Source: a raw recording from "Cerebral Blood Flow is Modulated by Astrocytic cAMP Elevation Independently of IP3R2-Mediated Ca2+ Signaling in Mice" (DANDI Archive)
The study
The authors express bPAC, a bacterial adenylyl cyclase that makes cAMP under blue light, in mouse cortical astrocytes by AAV. They ask whether a rise in astrocyte cAMP changes vessel diameter and whether that needs calcium release through IP3R2.

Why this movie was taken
It is one of many recordings, made in IP3R2 wild-type and knockout mice for comparison; it was not chosen for what it shows. This mouse is wild-type, male, 15 weeks, awake. Somatosensory cortex is seen from above with a one-photon macroscope. Astrocytes carry Pink Flamindo (brighter when cAMP rises); vessels are dark and single cells are not resolved. Left: fluorescence, fixed contrast. Right: smoothed change from the first 18 s, from -12% (black) through mid-grey (none) to +12% (white). Blue light is on from 18.9 to 19.9 s; the even flash then is light leaking into the camera. The clip is an excerpt (raw frames 231-830 of 1600), 0 to 119.2 s, 150 frames about 0.8 s apart, each averaging 4 raw frames. Scale not recorded. Motion and bleaching are uncorrected; blood volume, movement and bleaching also change brightness.

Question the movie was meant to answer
Does Pink Flamindo brightness over the cortex and vessels change after the blue-light pulse and, if so, when, where and in which direction?

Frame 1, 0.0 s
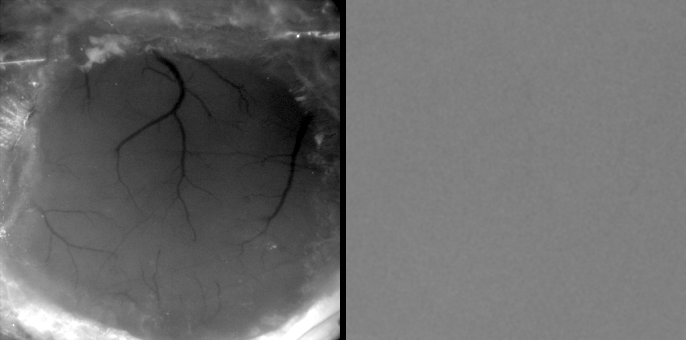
Astrocytes tile this patch of somatosensory cortex, and their endfeet wrap the arterioles, capillaries and venules that supply it. In general, astrocyte cAMP is set by adenylyl cyclases that make it from ATP and phosphodiesterases that break it down, and it acts through effectors such as PKA and Epac. Here the astrocytes carry bPAC, so blue light should make cAMP inside them without a neuromodulator receptor being engaged. Pink Flamindo should brighten if cAMP rises. The experiment asks whether that rise changes vessel diameter, and whether calcium release through IP3R2 is needed. This wild-type mouse still has that channel.

The cortex is now in its unstimulated, awake state. Pial vessels branch across the surface and taper into finer side branches, dark because haemoglobin absorbs light; whether each trunk is an artery or a vein cannot be settled from this frame. The tissue between them gives a diffuse signal summed over many astrocytes, plus background. The brighter rim is probably bone, cement or other tissue at the window edge, not astrocyte cAMP. The change map is almost uniformly mid-grey, with no vessel pattern, so Pink Flamindo brightness sits at its baseline average. This says nothing about absolute cAMP, and changing blood volume could later mimic or mask a sensor response.

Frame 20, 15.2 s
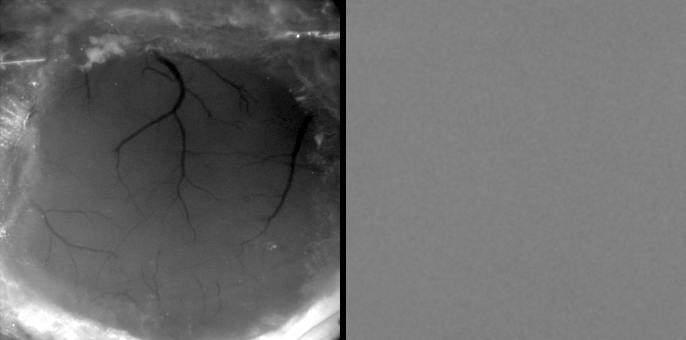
The cortex is still at rest before the blue pulse, and its blood supply may fluctuate slightly while astrocyte Pink Flamindo shows no sustained change. The central pial trunk, its side branches and the lateral trunk became faintly brighter than the cortex between 4.8 and 7.2 s, peaking near 6.4 s, and the trunks turned faintly darker between about 10.4 and 12.8 s. The surrounding tissue shifted the same way by about half a percent, and by 15.2 s the map was nearly uniform again.

A signal that follows vessels and reverses within seconds fits a change in vessel calibre or blood content better than astrocyte cAMP: less haemoglobin lets more light through, more absorbs it. Awake cortex commonly shows such spontaneous vasomotion and arousal-linked dilation. However, tissue outside the window swung with the cortex, most strongly near the lateral trunk, so part of it is probably a shared change in focus or brain position. The vessels barely shifted sideways, so ordinary lateral movement is not the cause. These swings, up to about 0.7% on the central trunk, occurred without bPAC stimulation, so a response to the pulse must be larger or longer-lasting to stand out.

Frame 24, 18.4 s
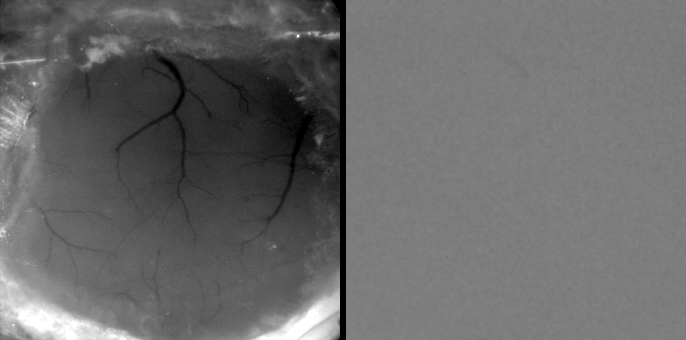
The cortex is still unstimulated in the last moments before the blue pulse, and its vessels may carry slightly more blood than their baseline average. From 16.8 s the upper central pial trunk turned faintly darker than baseline, joined briefly by the large lateral trunk. The mark on the central trunk persisted at 17.6 s and was shorter and weaker by 18.4 s, while the tissue as a whole sat slightly below its 15.2 s level.

This resembles the darkening at 12.8 s, so the central trunk seems to wax and wane in blood content, probably through spontaneous vasomotion or changes in arousal. The dimming of the tissue, about 0.3%, is equal inside and outside the window, so a small shared change in focus or illumination, or bleaching, explains it better than extra blood in the cortical capillaries, and it does not show a fall in astrocyte cAMP. No flash has appeared yet, so bPAC cannot account for any of this. The response to the pulse will start from a baseline that is already drifting slightly.

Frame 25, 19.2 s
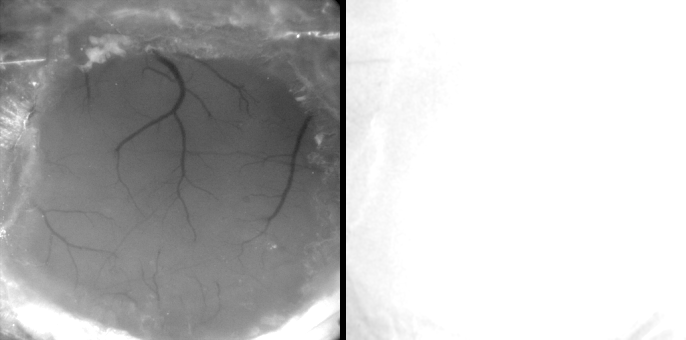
The blue pulse is now reaching the astrocytes, so bPAC should be starting to turn ATP into cAMP, although this frame cannot show it. In other work, blue light absorbed by bPAC's flavin switches on the cyclase within a fraction of a second, and the enzyme then stays active for several seconds to tens of seconds in the dark. A one-second pulse can therefore drive cAMP synthesis well after the light goes off.

The abrupt brightening is leaked blue light, not Pink Flamindo: the blood-filled pial trunks lighten along with the tissue, and the change map saturates almost everywhere, least over the already bright rim, as expected if a roughly even amount of light is added. Any sensor rise or blood-volume change is hidden beneath it. The pial vessels keep the same course and show no obvious calibre change. The astrocyte response can only be judged once the light is off.

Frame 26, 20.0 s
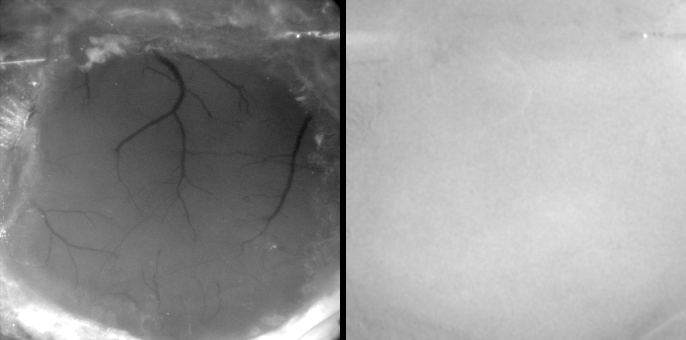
The blue pulse is ending, and the astrocytes should now be entering the phase in which bPAC keeps making cAMP in the dark, but this frame cannot yet show whether Pink Flamindo has responded. The brightness has fallen sharply from the saturated flash, yet the change map remains several percent above baseline almost everywhere, including tissue outside the window that probably has little or no sensor. The central trunk stands out as faintly brighter than the cortex beside it.

That pattern best fits a remnant of leaked light, because this averaged frame probably still includes the last part of the pulse. An even addition of light gives dark, blood-filled vessels the larger percentage gain. A small loss of blood from the trunk could also brighten it, and a quick cAMP rise may be mixed in, but neither can be separated here. The pial vessels show no obvious calibre change.

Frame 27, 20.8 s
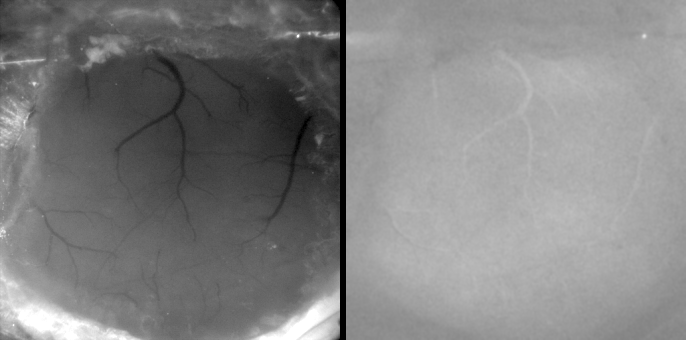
The astrocytes are now in the first second after the pulse, when bPAC should still be making cAMP, and the cortex stays about 4-5% above baseline as the rest of the flash clears. Tissue outside the window has fallen to about 2%, so part of the excess may be an early Pink Flamindo rise. A blue-light effect on the sensor itself is an alternative, since Pink Flamindo is built on mApple, but cells carrying the sensor without bPAC responded little to blue light (PMC5544736).

The pial vessels have brightened further relative to the cortex: the central trunk and its branches, finer branches on either side and, more weakly, the lateral trunk stand out together. A fading leak should weaken vessel contrast, not strengthen it. The vessels may hold less haemoglobin, through constriction or a spontaneous swing, but the whole cortex has also begun to shift very slightly sideways, so movement probably contributes. The excess on the central trunk, about 0.7%, is no larger than its spontaneous swing near 6.4 s, so it need not be a response to light. No narrowing is resolved, and because the vessels brightened, there is no sign yet of dilation.

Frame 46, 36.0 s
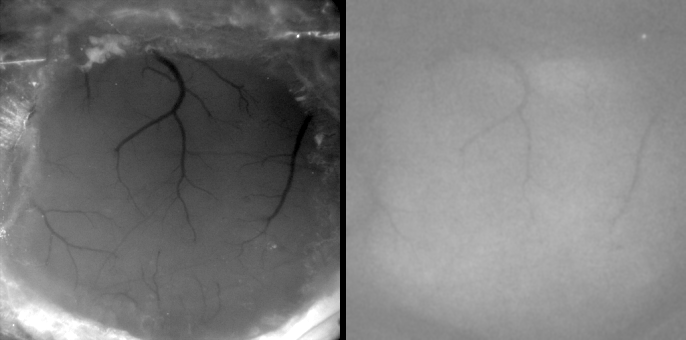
Astrocyte cAMP has probably risen across the cortex and stayed up: the tissue peaks near 26 s at about 4-5% above baseline, holds close to that until about 34 s, then begins to ease. Tissue outside the window holds about 2%, so part of the gain is shared, perhaps light scattered from the cortex or drift, but some 2-3% is confined to the cortex. This outlasts any leaked light. It fits cAMP synthesis by bPAC, which decays slowly in the dark, outpacing phosphodiesterases. Lasting photoactivation of Pink Flamindo or a loss of capillary blood remains possible. The gain is uneven: the lower cortex and a patch beside the upper central trunk exceed the upper cortex on the trunk's other side by about one percentage point, perhaps from denser bPAC or sensor expression.

The large vessels do not hold one state. They lose their brightness by about 24-25 s, are darkest relative to the cortex at 27-28 s, brighten again at 33.6 s and are dark once more by 35.2-36.0 s. The cortex shifts slightly sideways at 21-24 s and 32-34 s, so movement contributes to both bright phases. It is nearly still during the dark phase at 26-31 s, where more blood, or a smaller sensor gain over vessels, is likelier. No sustained dilation is established.

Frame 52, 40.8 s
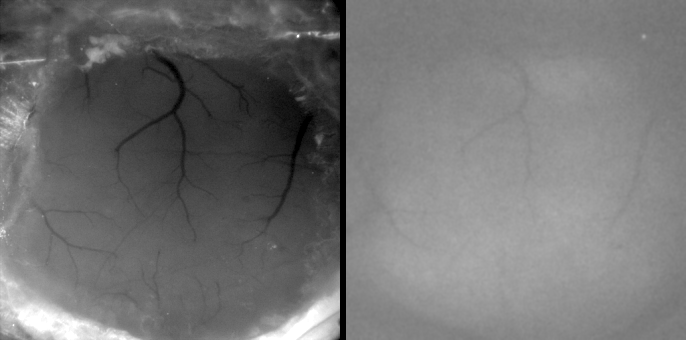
Astrocyte cAMP probably remains raised about 21 s after the pulse, and in the lower cortex there is no clear sign yet that it is falling. The cortex dims by about 1-1.5% over these 5 s, but tissue outside the window dims by about 1% too, so most of the loss is bleaching or another shared drift. The excess over the surroundings stays near 3% in the lower cortex and shrinks only modestly in the upper cortex, to about 1.3%, and in the patch beside the upper central trunk, to about 2%. There, phosphodiesterases may be starting to overtake bPAC as its activity decays in the dark, although more capillary blood could also dim the tissue.

The central trunk, its branches and the lateral trunk stay darker than the cortex throughout. Their contrast weakens at about 38-40 s without disappearing, then strengthens slightly by 40.8 s. A modest, continuing darkness fits extra blood in the vessels, but the trunk remains above its own baseline, so part of the contrast may reflect a smaller sensor gain over vessels, and sustained dilation is still not shown.

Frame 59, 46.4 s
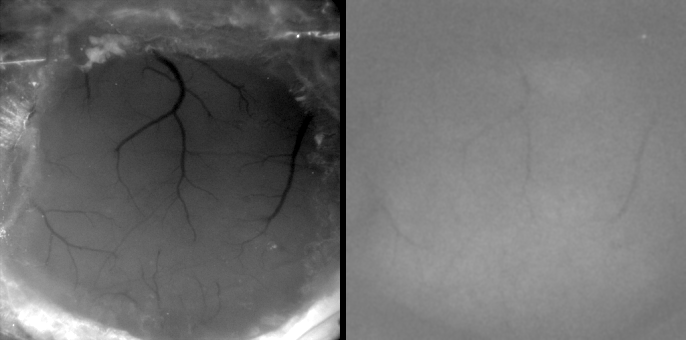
Astrocyte cAMP is probably still well above rest in the lower cortex 27 s after the pulse, while the upper cortex is losing its gain. The whole field dims by 43.2 s, recovers slightly at 44.0-44.8 s, then dims further by 46.4 s. Tissue outside the window follows nearly the same course, so most of this is shared drift, perhaps bleaching or focus. Against those surroundings the lower cortex keeps nearly 3%, while the upper cortex has fallen to under 1%, with the patch beside the central trunk about twice that. Phosphodiesterases overtaking a fading bPAC earlier in the upper cortex would give this gradient, as would a weaker initial cAMP rise there.

The vessels go through another cycle. The central trunk turns faintly brighter than the cortex at 44.0 s, when the lateral trunk just merges with it, and both are dark again at 45.6-46.4 s. This is too fast for the slowly changing sensor gain to explain alone. Renewed filling with blood, probably vasomotion or arousal-linked, fits, and no sideways shift accompanies it, but the tissue outside the window swings in step, so a focus change remains possible. Sustained dilation is still not shown.

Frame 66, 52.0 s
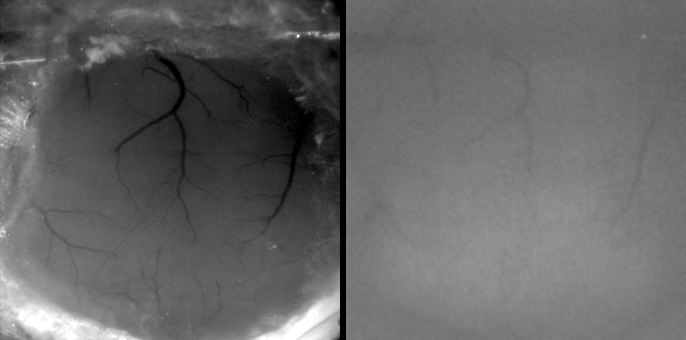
Astrocyte cAMP is probably still raised in the lower cortex 32 s after the pulse: it keeps about 3% over tissue outside the window, little changed since the plateau. The upper cortex has dimmed to about 1% below its own baseline and keeps less than 1% over its surroundings, and the bright patch beside the central trunk has almost gone, so cAMP there has probably been largely cleared by phosphodiesterases. The dimming of the whole field is mainly shared: tissue outside the window drops more than 1% in one step at 49.6 s and ends near 2% below baseline, most strongly near the head of the lateral trunk. Focus, tilt or bleaching, not cAMP decay, must dominate that loss.

The vessels swing quickly on top of this. The dark traces fade by 47.2 s, and at 48.0-48.8 s the central and lateral trunks and their branches are all bright. They then darken together. The lateral trunk, which started less bright, is already darker than the cortex by 49.6-50.4 s, and the central trunk crosses over by 51.2 s. The two therefore share one swing rather than refilling clearly in turn. No sideways shift accompanies it, but tissue outside the window brightens and dims with it, so a focus change is as likely as blood filling.

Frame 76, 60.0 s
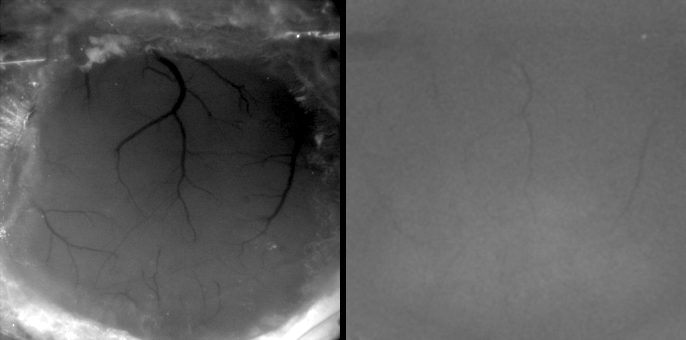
Astrocyte cAMP has probably returned close to rest in the upper cortex by 40 s after the pulse, but not in the lower cortex. The lower cortex dims to slightly below its own baseline, yet tissue outside the window falls further, to between 2 and 3% below, so it still stands about 2% above its surroundings. The upper cortex is level with them. Phosphodiesterases clearing cAMP as bPAC activity decays would remove the regional gain, first above and then below. Most of the dimming in these 8 s is shared with the surroundings, so it is not a measure of cAMP loss.

The vessels reverse again. Their dark traces weaken at 52.8-55.2 s, the central trunk is bright at 56.0 s as the whole field lightens, and the lateral trunk only rises level with the cortex, at 56.0 and 58.4 s. Both are darker by 60.0 s. From about 54 s the cortex creeps slightly sideways and stays displaced, and the upper central trunk shows faint paired edges, so movement now contributes to the vessel traces. No lasting diameter change is shown.

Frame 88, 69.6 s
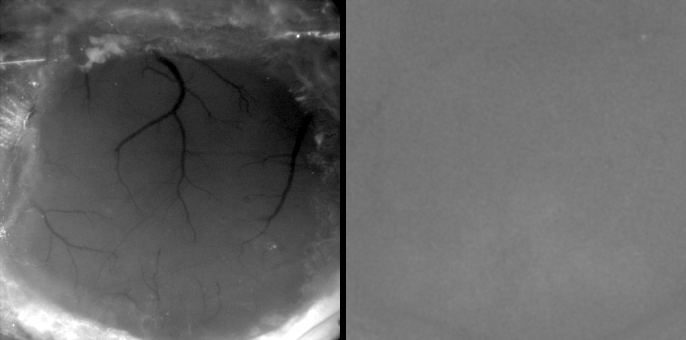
Astrocyte cAMP is probably at rest in the upper cortex 50 s after the pulse, but a shrinking rise persists in the lower cortex, which still stands a little over 1% above its surroundings. Tissue outside the window and the cortex brighten together by about 1% at 64.8 s. In the same moment the brain slides back from the small sideways displacement it had held for about 10 s, so a change in brain position or focus explains the earlier shared dip and its recovery better than bleaching, which does not reverse, or a second rise in cAMP.

The vessels swing again. The central trunk shows paired edges while the brain is displaced. After it slides back, the central trunk, its branches and the lateral trunk brighten together from about 66.4 s, peak near 67.2 s and merge with the cortex by 69.6 s. The brightening outlasts the slide itself, so a brief loss of blood after the animal moved is possible. In awake mice, locomotion is followed by an early haemoglobin decrease in large draining and meningeal veins, but not in pial vessels of the barrel cortex (PMC11931294). Whether these trunks behave like that is unknown, and neither lasting dilation nor constriction is shown.

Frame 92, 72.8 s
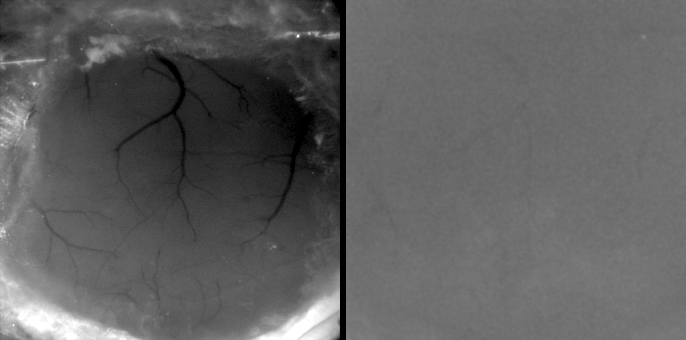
Astrocyte cAMP has probably settled near its starting level in the upper cortex 53 s after the pulse, and the remaining excess in the lower cortex is just under 1% over its surroundings and still shrinking. There is no second rise. The whole field dims slightly, most clearly at 70.4 s and again by 72.8 s, leaving the cortex about 1-2% below its own baseline. Tissue outside the window dims by the same amount, so bleaching or a small focus or position shift explains this better than phosphodiesterases pushing cAMP below its resting level.

The pial vessels are quieter than before. The central trunk and its branches stay almost merged with the cortex until 72.0 s, then return as thin, faint dark traces at 72.8 s, as does a vessel at the window's side. This may be the start of another slight refilling with blood, but it is no larger than the swings before the pulse, and no lasting dilation is shown.

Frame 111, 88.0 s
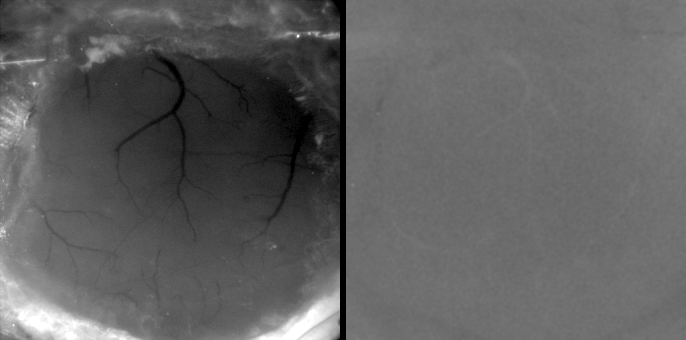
Astrocyte cAMP has probably returned to about its starting level across the cortex by 68 s after the pulse, and nothing suggests a second rise. The excess in the lower cortex shrinks from just under 1% to about half a percent at 80-86 s and is gone by about 88 s. Cortex and surroundings meanwhile drift down together, to about 2.5% below baseline at 85.6 s. This shared loss fits bleaching or a small focus drift better than phosphodiesterases driving cAMP below rest.

The pial vessels make small swings in both directions. The faint dark traces at 72.8 s give way to a brief brightening of the central and lateral trunks at 76.0 s, then a faint darkening at about 78.4 s and a weak brightening at 84.8 s, so no sustained refilling develops. By 88.0 s the central trunk and its side branch are again faintly brighter than the cortex, with weaker traces on the lateral trunk and a lower vessel. They may briefly hold less blood, but tissue outside the window near the lateral trunk brightens too and the cortex shifts slightly, so movement or focus shift probably contributes. No lasting diameter change is shown.

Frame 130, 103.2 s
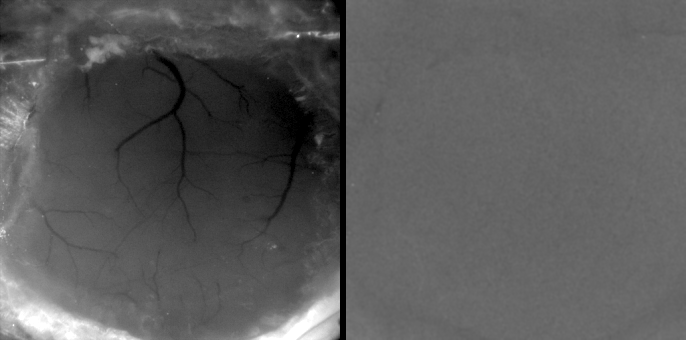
Astrocyte cAMP shows no new change up to 83 s after the pulse, and Pink Flamindo probably reports a level close to rest. The cortex stays a little below its baseline, with no region standing out from its surroundings. The slow dimming to about 2.5% below baseline is shared with tissue outside the window, so bleaching or a small focus drift explains it better than phosphodiesterases pulling cAMP below its starting level. A small cAMP change hidden by this drift cannot be excluded.

The pial vessels have not settled. The central and lateral trunks brighten most at 88.8 s and merge with the cortex by about 91 s, then brighten together again at 93.6-94.4 s and 96.8 s before going quiet from about 98 s. Each swing lasts a few seconds and, at up to about 0.8% on the central trunk, matches the spontaneous swing before the pulse. Brief losses of blood through vasomotion or arousal could do this, but the whole field, including tissue outside the window, lightens at about the same times, so focus or movement probably contributes. All reverse, and no sustained dilation or constriction is shown.

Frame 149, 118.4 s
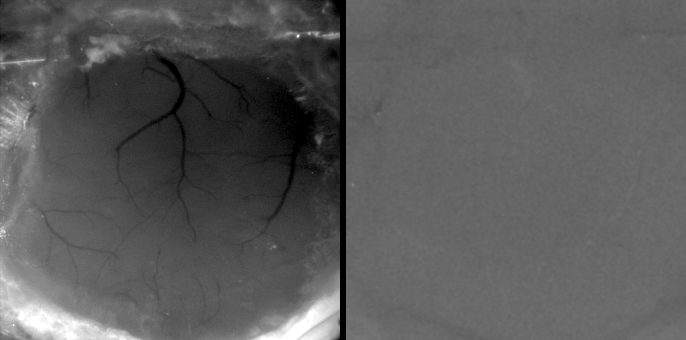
Astrocyte cAMP still shows no new change 98 s after the pulse, since the cortex stays about 2.5% below baseline and level with its surroundings. The vessels keep swinging: the central trunk and its branches brighten briefly at 104.0-104.8 s, then these vessels and the lateral trunk stay bright together for about 4 s, from 108.8 to 112.8 s. By 114.4-115.2 s the central trunk has merged with the cortex and the lateral trunk is faintly dark. A weak brightening of the central trunk returns at 116.8 s and leaves a faint trace at 118.4 s.

Brief blood loss could do this, but tissue outside the window, especially near the lateral trunk, brightens during the longest swing, so movement or a focus shift probably contributes. That swing reaches about 1% on the central trunk, more than at 20.8 s, at a time when bPAC should be largely inactive. The vessel brightening at 20.8 s therefore need not have been a response to light.

Overall, a rise across the cortex probably reports astrocyte cAMP. Measured against the surroundings, it halved by about 46 s in the upper cortex and about 65 s in the lower cortex, and was gone by about 88 s. Sensor photoactivation is not excluded. The vessels show reversible swings without an established lasting diameter change.

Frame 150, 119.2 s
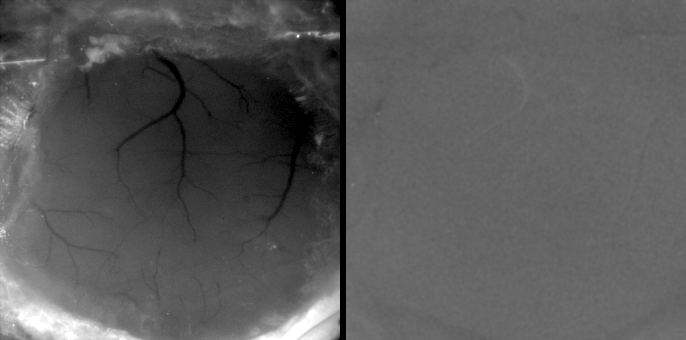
Astrocyte cAMP shows no further change in this last 0.8 s: the cortex stays evenly a little below its baseline and level with the tissue outside the window, so the recording ends with no Pink Flamindo response left to see, although slow drift could hide a small one.

The upper central trunk keeps its faint bright trace, now slightly clearer toward its side branch, while the lateral trunk's weak bright trace has given way to an equally weak dark one. Individual vessels can change blood content separately, but these marks are no larger than the usual flicker between frames, and a slight movement would also produce them. They do not establish constriction of one trunk or dilation of the other. The pial vessels therefore finish close to their starting state, and whether the earlier cAMP rise altered their diameter remains unresolved here.

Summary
Cortical astrocytes wrap their endfeet around vessels and set cAMP by balancing cyclases against phosphodiesterases; bPAC adds a cyclase driven by blue light. Before the pulse (0-18.4 s), Pink Flamindo stayed near baseline while the pial trunks wavered by up to about 0.7%. The flash at 19.2 s hid any early response, and leaked light probably still contributed at 20.0 s. From 20.8 to about 34 s the cortex held about 4-5% above baseline, against about 2% in tissue outside the window, so astrocyte cAMP probably rose broadly. From 35 s the whole field dimmed, largely a drift shared with the surroundings. Measured against those surroundings, the gain faded from the upper cortex by about 60 s but stayed near 3% in the lower cortex until about 52 s, halved there by about 65 s and was gone by about 88 s, probably as phosphodiesterases overtook waning bPAC. The field ended about 2.5% below baseline, uniformly. Pial vessels switched repeatedly between brighter and darker than the cortex throughout, including before the pulse. Blood content and movement or focus both probably contributed, and no lasting diameter change was established.

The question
Partly. Pink Flamindo brightness over the cortex rose after the pulse. The rise is interpretable from 20.8 s, peaked near 26 s and held until about 34 s. Relative to the surroundings it was still about 3% in the lower cortex at 46.4 and 52.0 s, when the upper cortex kept less than 1%. At 72.8 s just under 1% remained, only in the lower cortex, and at 119.2 s no regional response remained. Vessels changed in both directions: brighter than the cortex at 20.8 s, darker at 27-28, 36.0 and 46.4 s, bright at 48.0-48.8 s, dark at 52.0 s, bright near 67 s. Equal or larger brightening at 6.4 s and 108.8-112.8 s shows such swings need not follow light. Sensor photoactivation, blood volume and movement remain alternatives, although blue light alone did little to Pink Flamindo in cells without bPAC (PMC5544736), so neither a cAMP-specific signal nor dilation is proven.

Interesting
1. The response was uneven. The lower cortex and a patch beside the upper central trunk rose most, and the lower cortex held its gain about 20 s longer than the upper. Another recording of the same mouse shows the same order. Astrocytes there may express more bPAC or sensor, receive more light, or clear cAMP more slowly. Confidence is high in the pattern, low in the cause. Mapping expression and light, using sensor-only controls and inhibiting phosphodiesterases would test this.

2. Separate trunks swung almost in step, and tissue outside the window often swung with them. Shared arousal or body movement could set these swings through blood content, focus or both. Small sideways shifts of the brain at 21-24 s, 32-34 s and 54-66 s accompany some swings but not others. Confidence in a blood origin is low. Motion correction, pupil and locomotion tracking, and direct diameter measurement would separate these.

3. The central and lateral trunks were on average about half a percent darker than the cortex from 25 to 47 s, while the cortex was brightest. Other recordings, including one from a knockout mouse, also show vessels darker than cortex while the sensor signal is high, which fits a smaller sensor gain over vessels as well as more blood. Apparent widths of the central branches stayed within about 5% of baseline. Confidence in dilation is low. Two-photon imaging with a plasma dye, with and without bPAC, would test it.

